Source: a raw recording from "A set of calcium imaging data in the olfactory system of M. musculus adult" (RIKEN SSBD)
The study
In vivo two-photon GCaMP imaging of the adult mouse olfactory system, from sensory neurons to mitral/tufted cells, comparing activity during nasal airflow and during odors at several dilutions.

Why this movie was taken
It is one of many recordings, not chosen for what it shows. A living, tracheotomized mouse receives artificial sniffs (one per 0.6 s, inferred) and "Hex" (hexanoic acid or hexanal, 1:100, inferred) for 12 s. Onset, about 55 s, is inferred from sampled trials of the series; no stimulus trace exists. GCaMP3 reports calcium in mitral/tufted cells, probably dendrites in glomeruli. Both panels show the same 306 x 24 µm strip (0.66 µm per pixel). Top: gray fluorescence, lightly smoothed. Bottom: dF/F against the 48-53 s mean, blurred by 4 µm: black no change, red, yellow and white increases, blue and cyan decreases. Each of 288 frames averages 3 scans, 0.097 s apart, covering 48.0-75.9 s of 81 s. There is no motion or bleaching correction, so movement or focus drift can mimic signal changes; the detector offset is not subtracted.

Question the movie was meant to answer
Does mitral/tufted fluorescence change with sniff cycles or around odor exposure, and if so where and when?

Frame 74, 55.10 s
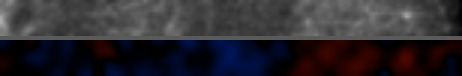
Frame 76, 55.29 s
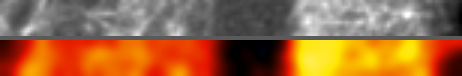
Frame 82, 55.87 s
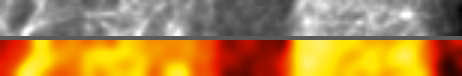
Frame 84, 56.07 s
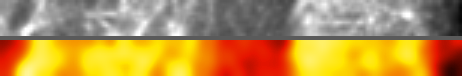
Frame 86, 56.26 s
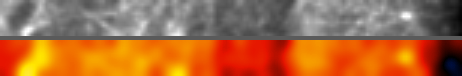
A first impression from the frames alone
Airflow-driven tissue is excited briefly, then suppressed and unlocked from the sniffs during presumed Hex. Seen: before Hex this tissue has the strongest 0.6 s rhythm in the strip (about 13% either side of its running mean). It then rises smoothly to about 45%, crosses its pre-odor mean near 58.1 s and sinks to 20-30% below by 62-67 s with little sniff wave. The rhythm returns around 68 s, within about a second of the last odor wave. My notes record the same pattern in three other trials of this field. Established: periglomerular and short-axon circuits can inhibit other glomeruli, and odorants can inhibit some sensory neurons. Inference: an odor may remove one glomerulus's airflow signal while its neighbours are excited, so airflow and odor signals would interact instead of adding. The smooth early rise without a sniff wave is unexplained; it could include scattered light or slow spillover excitation. No clean-air trial or sniff trace exists.

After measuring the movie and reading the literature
Odor weakens a neighbouring spot's airflow rhythm
In one field of a mouse's smell centre, a patch of tissue that pulsed with every artificial sniff lost most of its pulse and dimmed below its resting level while a presumed odor excited its neighbours, then pulsed again afterwards, in all four trials examined.

Limits first: no clean-air trial, second odor, stimulus trace or depth stack exists here, so odor as the cause and any mechanism are untested. The count is one structure in one field, in four of four trials.

At one end of the strip, beyond a dark gap, lies the rim of a structure mostly outside the frame. Before the presumed odor its sniff rhythm is 12-13% of its brightness at 1.666 Hz, against 3-5% in the two large responding areas. When those areas light up near 55 s the rhythm drops to 1-3% and stays at or below about 5% until about 67 s; every two-sniff odor window lies below the weakest pre-odor window in all four trials. The mean rises, crosses baseline at 57.6-58.7 s and sinks 24-34% below it, deeper than its usual trough between sniffs. Half the rhythm is back near 67 s in three trials, as the neighbours' waves fade; the fourth is blurred by an early bump.

Sniffing did not stop: neighbours keep strong 0.6 s waves. Saturation does not fit a dim signal. Stray light from the neighbour is nearly in phase, so it would add. Lateral shift is too small. Pure defocus would lower rhythm and brightness together; rhythm fell more in 16 of 16 windows, though one gap-subtracted value, 0.81, is close to that prediction. Depth movement therefore remains possible, at about 0.1.

Three parts of the first reading narrow. The early rise has the same absolute size in the rim and the dark gap, so much of it is shared diffuse signal; subtraction leaves a modest excitation for about two sniffs. The rhythm is weakened rather than abolished, creeping up late in the odor, partly perhaps as leaked light. And loss at the very first sniff is insecure, since two trials keep most of it after gap subtraction.

The best explanation is odor suppression of a baseline-active glomerulus, including most of its airflow-driven part. Receptor inhibition, adaptation and lateral inhibition cannot be separated. Elsewhere, suppressed mitral/tufted calcium nearly always came with suppressed glutamate, and such suppression persisted under GABA-B block but not glutamate block.

The nearest paper opened, PMC8059884, reports suppressed and biphasic glomeruli and odorant-specific loss of respiratory coupling. What is left is following one clean-air rhythm through its weakening and return. The probable source, Iwata et al. 2017, could not be read and may plot these trials.

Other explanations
1. Out-of-phase light from neighbour A cancels the rhythm: about 0.03. A's waves are within about 25 degrees of the edge's pre-odor rhythm (B within about 41), so leak adds. Edge on A's waves: slope 0.17-0.25, r 0.39-0.53. Leak can supply some or all of the residual rhythm and 30-46% of the early rise.
2. Odor-locked depth movement: about 0.1, not excluded. Pure defocus predicts rhythm falling in proportion to brightness. Rhythm/brightness relative to pre-odor is below 1 in 16 of 16 windows: 0.13-0.52 raw, 0.09-0.81 after gap subtraction. Against my reading: 0.81 (trial 20, 64.3-66.7 s) is close to that prediction, and a dim diffuse background would lower the raw ratio. The rim profile also flattens late, as either suppression or defocus would give. Best evidence against: the early rhythm loss while brightness is raised.
3. Indicator saturation: about 0.03; rhythm stays weak below baseline.
4. Sustained excitation, then sensory adaptation or depolarization block: compatible. For: early rise, slow decline. Against: the rise is shared with the gap.
5. Direct odorant inhibition of sensory neurons: compatible, untested.
6. Interglomerular inhibition: compatible, untested.
7. Sniffing stopped: rejected; neighbours stay locked at 0.6 s.
8. Averaging or excerpting: unlikely. Averaging 3 scans gives about 6 samples per sniff throughout; blurred dF/F is not used; high-passed noise shows no strong temporal smoothing (lag-1 -0.35 to -0.44, white -0.5). The missing detector offset changes percentages, not signs. The crop hides most of the structure and allows edge and gap light to mix.

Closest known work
NEAREST: PMC8059884 (opened): glutamate onto mitral/tufted dendrites; suppressive 7.2% and biphasic 3.5% of glomerulus-odor pairs; the same glomerulus can be respiration-coupled for one odorant and uncoupled for another; suppressed calcium nearly always has suppressed glutamate. Left as new: following one clean-air rhythm through its weakening and return around one odor, which the passages read do not describe.
PMC8578712 (opened): mitral/tufted glomerular GCaMP6f, artificial inhalation; odor decreases read as inhibition of ongoing spiking, persisting under GABA-B block, eliminated by APV+NBQX. No clean-air rhythm in passages read.
PMC6597857 (opened): inhalation-linked suppression of ongoing mitral/tufted activity; cites Economo 2016 for more suppression at 2 Hz inhalation.
PMC11908152 (opened): glomerular suppression scales with excitation of others; no rhythm analysis in passages read.
PMC13116878 (opened): airflow-driven glomerulus-specific basal activity, permitting graded odor decreases; different indicator, awake mice.
PMC7073388 (opened): respiration-locked fluctuations differ between homologous glomeruli; no odor abolition in passages read.
PMC7335155 (opened): odor antagonism in sensory neurons; mixtures, not airflow.
PMC3610170 (opened): sniff-locked mitral/tufted signals.
PMC7378796 (opened): sniff-locking without odor.
PMC3027679 (opened): airflow drives respiration-locked firing in rat.
PMC6474342 (Economo 2016; tried, a check, not open): selective interglomerular inhibition.

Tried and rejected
First motion estimate failed on a function argument, redone with a high-passed image. Rejected as full explanations: saturation, lateral drift, anti-phase leak, loss of sniffing. Leak from A predicts +11 to +18% of F0 against +32 to +42% observed, so A's light alone does not make the early rise; the flat profile across the gap still points to a shared slow source. Gap subtraction is an upper-bound correction because the gap contains edge light. Defocus test added: against pure defocus in most windows, not decisive. Complete rhythm abolition and loss at the very first sniff were both withdrawn after a check.

